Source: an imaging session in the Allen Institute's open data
# A burst in the blank: inhibitory cells of mouse visual cortex rebound after a grating disappears

Show a mouse the same striped pattern again and again, and one might expect the inhibitory cells of its visual cortex to answer each time the stripes appear. In this mouse only about one in eight reliably did. For most of the others, the main event came while the screen was blank. After a small crest as the grating ended, the cells dipped together, and about 265 ms after the offset they surged together, from layer 1 down to the deepest level imaged.

This burst looks like a slow rhythm known from the visual cortex of awake mice. Here it can be seen across hundreds of inhibitory cells at once, in an animal still learning its task. The mouse also supplied a useful comparison. She worked for 38 minutes and then abruptly quit, while the same gratings went on for another 22.

## The cells and the task

Inhibitory cells in the cortex come in several families. Parvalbumin cells inhibit the cell bodies of excitatory neurons, and somatostatin cells inhibit their dendrites. VIP cells mainly inhibit other inhibitory cells. Layer 1, just under the surface, has its own inhibitory cells, which sit among axons arriving from distant areas. In this 100-day-old female, the calcium indicator jGCaMP8s was targeted to inhibitory cells of all families. The recording cannot tell them apart, so every family name given to a cell below is a guess.

Eight planes in primary visual cortex, 44 to 312 µm deep, were each imaged 10.6 times a second. They held 473 usable cell bodies once dim cells and possible duplicates were set aside. Signal sizes are percentage changes from a cell's usual fluorescence, an indirect measure of firing. Absolute delays are uncertain by a few tens of milliseconds.

The mouse was at an early stage of training in change detection, when gratings are flashed but photographs have not yet been introduced. A grating appeared for 250 ms, followed by 500 ms of grey, 4,802 times. Now and then it turned by 90°, and a prompt lick earned water.

While working, she caught 74 of 76 changes, typically in 0.41 s. She was also impulsive: once she had held back for two seconds, she licked at 31% of unchanged flashes. After quitting she caught none of 124 changes and licked just once, despite twelve free drops of water. She hardly ran at any point, though she often twitched the wheel under her feet.

## 1. Nearly the whole population pauses, then bursts

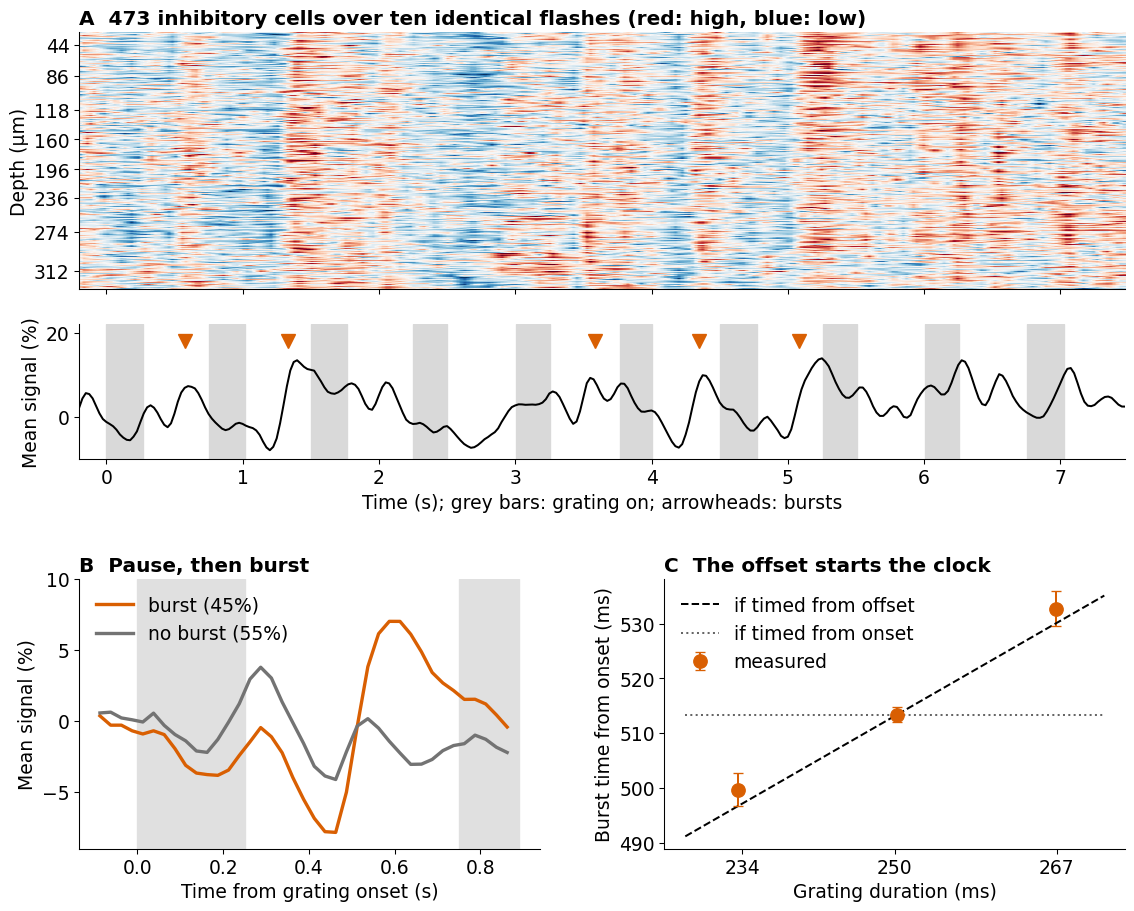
On 1,688 repeated flashes, three quarters of them after she quit, the mouse neither licked nor moved the wheel. On these, 63% of cells rose to a small crest as the grating ended. The population's signal then fell to a trough about 200 ms after the offset and rose sharply, by twice as much as before (panels A and B). This second rise was reliable in 409 of the 473 cells, or 86%. With flash times scrambled, at most three cells passed the same test. The cells at 44 µm, in layer 1, took part as widely as the rest (88%).

A full burst, meaning a population rise of at least 8% within 140 ms, followed 45% of these flashes. Its size varied continuously, but its timing hardly varied. The steepest rise came 265 ms after the offset, and half of all bursts fell between 255 and 278 ms. Shallow and deep cells shared each event: their rises correlated at 0.92 across flashes, though they were closely coupled at arbitrary moments too (0.85).

Movement of the brain is an unlikely cause. The wheel was still, and cells drifting into focus and cells drifting out of it both brightened, whereas a vertical jolt should affect them oppositely. The mesh of labelled fibres around the cells carried the burst too, but 340 cells kept it with that background fully subtracted.

In other work, visual stimuli set off oscillations of about 3 to 5 Hz in mouse visual cortex, especially when the stimuli are familiar (Einstein and colleagues, 2017; Gao and colleagues, 2021). Such rhythms have been tied to the loop between thalamus and cortex (Nestvogel and McCormick, 2022). The burst, which peaks about 300 ms after the first crest, may be one cycle of this rhythm. Thalamic cells fire a rebound volley when released from inhibition, and such a volley could recruit many kinds of cortical cell at once. Neither the thalamus nor the excitatory cells were recorded, so this remains an inference.

## 2. The grating's disappearance starts the clock

Activity between regular flashes could be anticipation. Later in this same task, VIP cells ramp up before each familiar image (Garrett and colleagues, 2020). An accident of the display separates anticipation from rebound here, because some gratings lasted one screen refresh less or more than intended.

Gratings lasting 234, 250 and 267 ms were followed by bursts at 500, 513 and 533 ms after their onset (panel C above). Across 1,518 bursts, each extra millisecond of grating delayed the burst by 1.00 ms, with a standard error of 0.07. A grating that began late but ended on schedule left the burst on schedule. The burst therefore keeps time from the offset. It is not timed from the onset or from the steady beat of the sequence.

Whether the burst happens depends partly on the preceding moment. When population activity at the end of the grating was in its lowest quarter, a burst followed 62% of the time. In the highest quarter the figure was 26%. One burst said little about the next, which came on 49% of flashes after a burst and 44% otherwise. This fits a rebound that is set up afresh on each flash and needs a spell of quiet to build.

## 3. A minority follows the grating, and depth matters

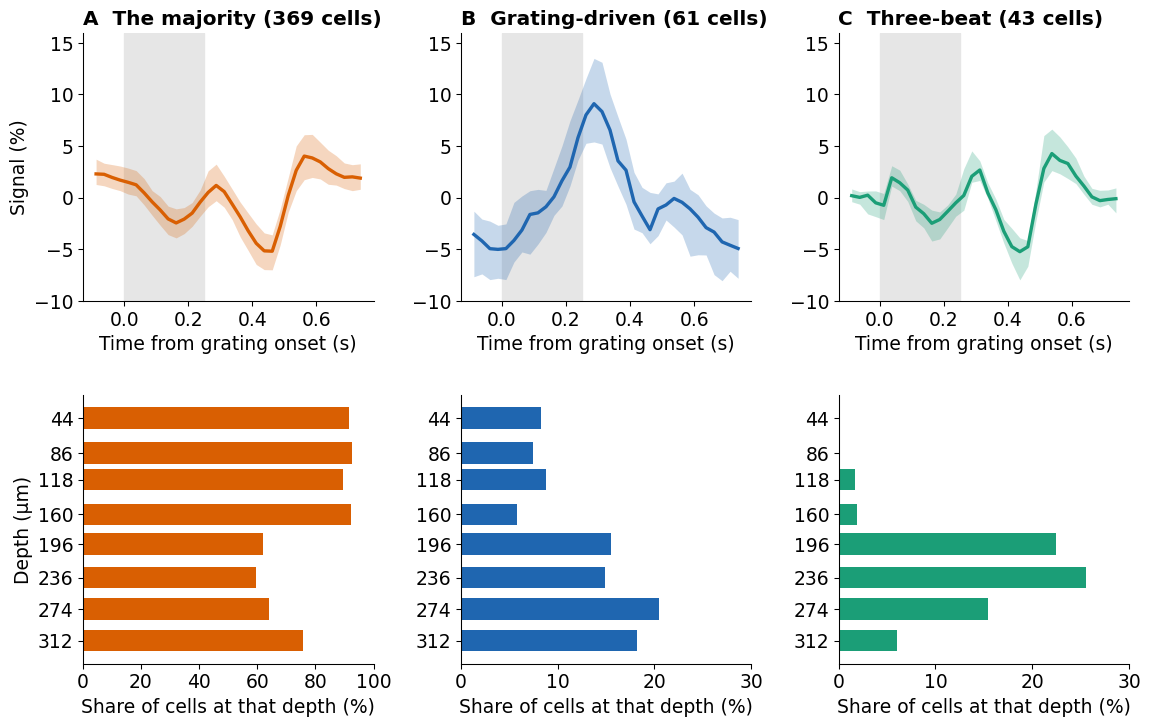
The upper panels show the median cell of three groups, with the middle half shaded and the grating marked in grey. The groups are convenient divisions of a continuum.

Only 61 cells, or 13%, reliably rose above their starting level during a repeated grating in the still mouse. They climbed throughout the flash and peaked just after its end. They made up 8% of cells down to 160 µm and 18% of those below. They were also the cells least involved in the burst: 20 of the 61 showed it, against 389 of the other 412. Somatostatin cells respond strongly to large gratings (Bugeon and colleagues, 2022), which makes them the natural guess for this group.

Another 43 cells beat three times per flash, at the onset, at the offset and in the burst. None lay in the top two planes, and 37 lay between 196 and 274 µm, where they made up a fifth of the cells. Their burst peaked about 50 ms earlier than the majority's. Parvalbumin basket cells, which follow their input quickly and are active in oscillating states, would fit. The surrounding fibres had the same three beats, but more than half of these cells kept the pattern with that background fully subtracted.

Many cells seem at first to be suppressed by the grating, since 290 (61%) dimmed while it was on. Much of this is the previous burst fading: these cells dimmed by about 6% after a burst and 2% otherwise. About 30% of all cells still dimmed when no full burst came before, and 20% when smaller bursts were excluded too. These last are the better candidates for true suppression, though in most the dimming showed only after background subtraction. They were twice as common in the upper four planes as in the lower four (28% against 13%). VIP cells and the related Sncg cells, both of which can be suppressed by visual stimuli, are plausible members.

## 4. Responses are weak after a burst, but were already weak before it

The next grating arrives about a quarter of a second after the burst. The grating-driven cells rose by 9.6% on flashes that followed a burst and by 13.2% on flashes that did not, a loss of about a quarter. Yet their response to the flash just before the burst was already down by about a fifth. Their peak level was lower on both flashes, and only a third of the later shortfall in that peak remained once the earlier one was allowed for.

After the mouse had quit, the population's response to a change also peaked lower following a burst, at 6% against 12%. That gap was fully accounted for by low activity before the burst.

Reduced responsiveness is a reported feature of the 3 to 5 Hz rhythm (Einstein and colleagues, 2017). Here the burst seems largely to mark a lull that is already under way, although lingering inhibition may add to it.

While the mouse worked, the peak response to a change was no lower after a burst. She also licked promptly at 33 of the 34 changes that followed one. A 90° turn may simply be too obvious for this much damping to matter.

## 5. The burst follows stillness more than willingness to work

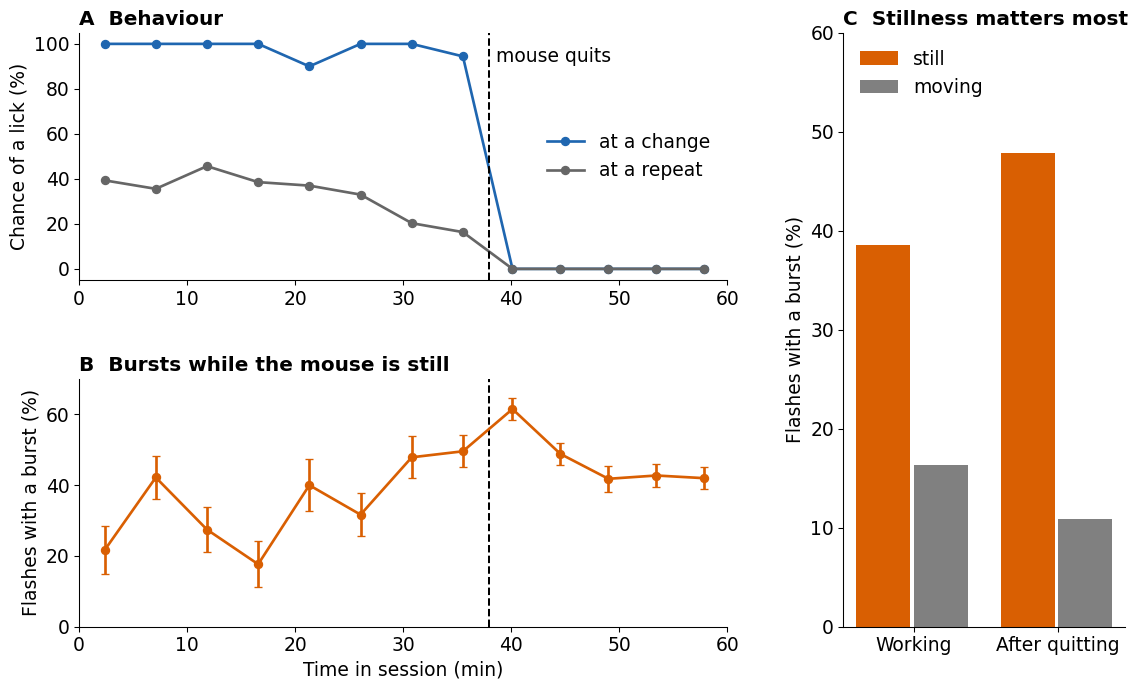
The mouse was at her most accurate just before she quit (panel A). Her licks at unchanged flashes fell from 39% in the first 25 minutes to 16% in the last five minutes of work, while she went on catching changes. She had earned about 0.8 ml of water by then, so fading thirst may explain both the restraint and the stop.

The burst was not a mark of having given up. While she worked, it followed 39% of flashes when she was still and 16% when she was moving or licking. After she quit, the figures were 48% and 11% (panel C). Bursts were far more common overall after quitting mainly because she sat still for more of the time.

There was a slower trend as well (panel B). In still moments, bursts followed 31% of flashes in the first 20 minutes and 50% in the last five minutes of work. They reached 59% in the five minutes after quitting and then settled at 44%. Growing familiarity alone would not predict that final fall. A dip in arousal around quitting is one guess, but no pupil measurements were available, and Einstein and colleagues found the rhythm at high and low arousal alike.

The cells showed no distinct switch at the moment of quitting. With movement and slow drift allowed for, about a fifth of arbitrary moments in the hour showed a larger step in activity levels.

## 6. A new orientation recruits most cells, even when it is ignored

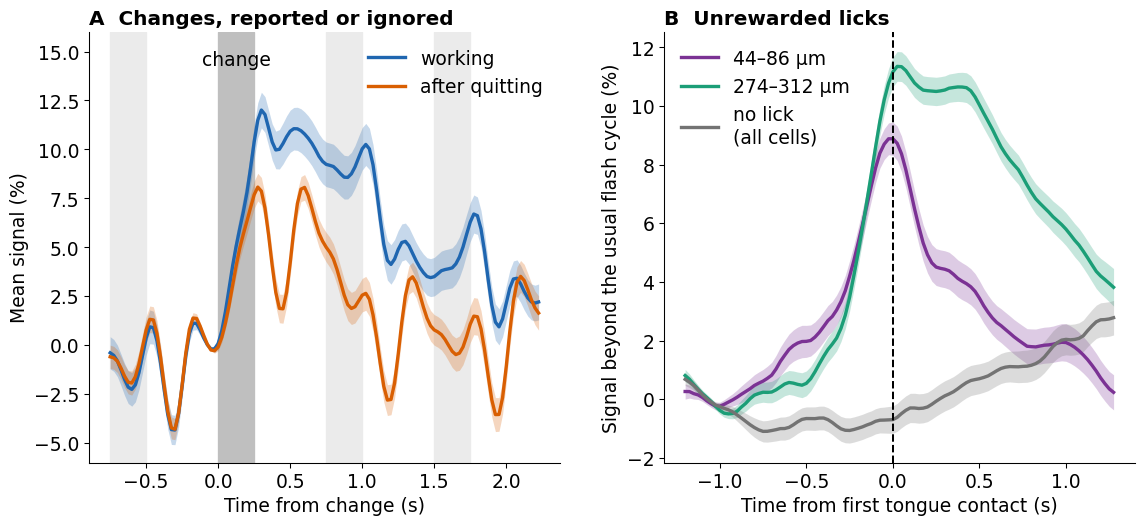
The cells that gave little to a repeated grating were far from blind. When the orientation changed, 352 cells (74%) responded more than to the preceding flash, and only three responded less. The population rose by 7.7% during a changed grating and not at all during the repeat before it. The recruits included 80% of the cells that dimmed during repeats, and 212 cells gave the extra response whichever way the grating turned.

The extra response was brief. After quitting, when licking no longer complicated matters, the population peaked 8.1% above its pre-change level on the changed flash and 2.7% above it on the next (panel A). By the third it was back at its usual 1.4%. The grating-driven cells dropped from 18% to about 11% and then held steady. They did not tire over the hour either, giving about 12% at both its start and its end.

Quitting left the early change signal largely intact, even though changes now came after about 11 repeats instead of 27. The pattern across cells distinguished a change from a repeat on 93% of held-out flashes while she worked and 94% afterwards. Between 50 and 150 ms, the extra response was 5.7% while working and 4.3% afterwards, a difference within the noise. The two diverged later, reaching 13.5% against 5.9% above the repeat around the time of the lick. Reported changes filled in the pause, and only 11% of changes during work were followed by a burst. Ignored changes were followed by one 46% of the time, like any other flash.

A likely mechanism is adaptation of the excitatory input, with inhibitory cells pooling fresh drive from whichever neurons prefer the new orientation. Models built on synaptic depression reproduce much of the behaviour in this task (Hu and colleagues, 2021). The mouse's 124 missed changes were not for want of a signal in these cells. Her failure to act probably arose further downstream.

## 7. Inhibitory cells rise before the tongue arrives

Before 238 unrewarded licks that began from rest, mostly false alarms to a flash, 391 cells (83%) became more active (panel B above). The population reached half its peak 200 ms before the tongue touched the spout, and peaked at 9% at the moment of contact. The body was not far behind: the wheel typically began to tremble 150 ms before contact and was clearly moving by 75 ms. Equally long waits that did not end in a lick showed no such rise.

Depth shaped what came next. Half a second after contact, cells in and near layer 1 had fallen to 39% of their peak, while those at 274 to 312 µm still held 88%. The shallow cells marked the start of the action, and the deep cells stayed up through it.

This is weak evidence for a decision signal. Wheel twitches without a lick recruited much the same cells during work, with a correlation of 0.72 between the two patterns (only 0.3 for movements after quitting). Activity before a flash also barely predicted whether it would draw a lick, once waiting time and similar factors were allowed for. The score was 0.52 to 0.57, where 0.5 is chance and 1 is perfect, and it reached only 0.63 during the flash.

Nor did most false licks look like imagined changes. Only 17% of those flashes produced a change-like pattern, although that exceeds the 4% of flashes with no lick. The rise more probably reflects a general signal for imminent movement, perhaps carried by feedback from other cortical areas or by acetylcholine. Face or eye movements that precede the wheel could also contribute.

## 8. The cells distinguish gratings that the task treats alike

The gratings came at four angles, 0°, 90°, 180° and 270°, which amount to two orientations. Sustained activity differed between the orientations in 220 cells (47%), where chance would give about four.

More surprisingly, 156 cells (33%) distinguished 90° from 270°. These gratings have the same orientation and presumably differ only in where the light and dark bars fall. The population identified which was showing in virtually all of 109 held-out runs of repeats. The other pair, 0° and 180°, was distinguished by only 51 cells (11%) and identified in 84% of runs. The inhibitory population therefore seems to retain the position of the bars, which pooling over many excitatory inputs might have been expected to erase.

Eye movements offer a guess at the asymmetry. Head-fixed mice move their eyes mostly sideways, during attempted head movements (Meyer and colleagues, 2020). That would scramble the retinal position of vertical bars and spare horizontal ones. If 0° is vertical, as is conventional, the weaker pair is the one expected. However, that pair stayed weaker once the mouse quit and sat still: identification from single flashes rose only from 80% to 87%, within the noise, while the other pair stayed at 98 to 99%.

## What this session suggests

In this one mouse, the inhibitory cells of the upper cortex had two kinds of activity. A minority, mostly deeper, followed each grating. Most joined shared events: a change of orientation, an approaching movement, or the rebound after a stimulus ended in a still animal. The rebound was sharply timed, and it fell in the grey interval that is often treated as a baseline.

A single session cannot show whether training created the burst, whether it persists in expert mice, or whether this transgenic line is unusually prone to synchrony. Quitting also happened only once, so it is entangled with thirst, elapsed time and a slow drift in focus. The rebound account does make a clear prediction: with much longer gratings or irregular gaps, the burst should still come about a quarter of a second after the stripes vanish.

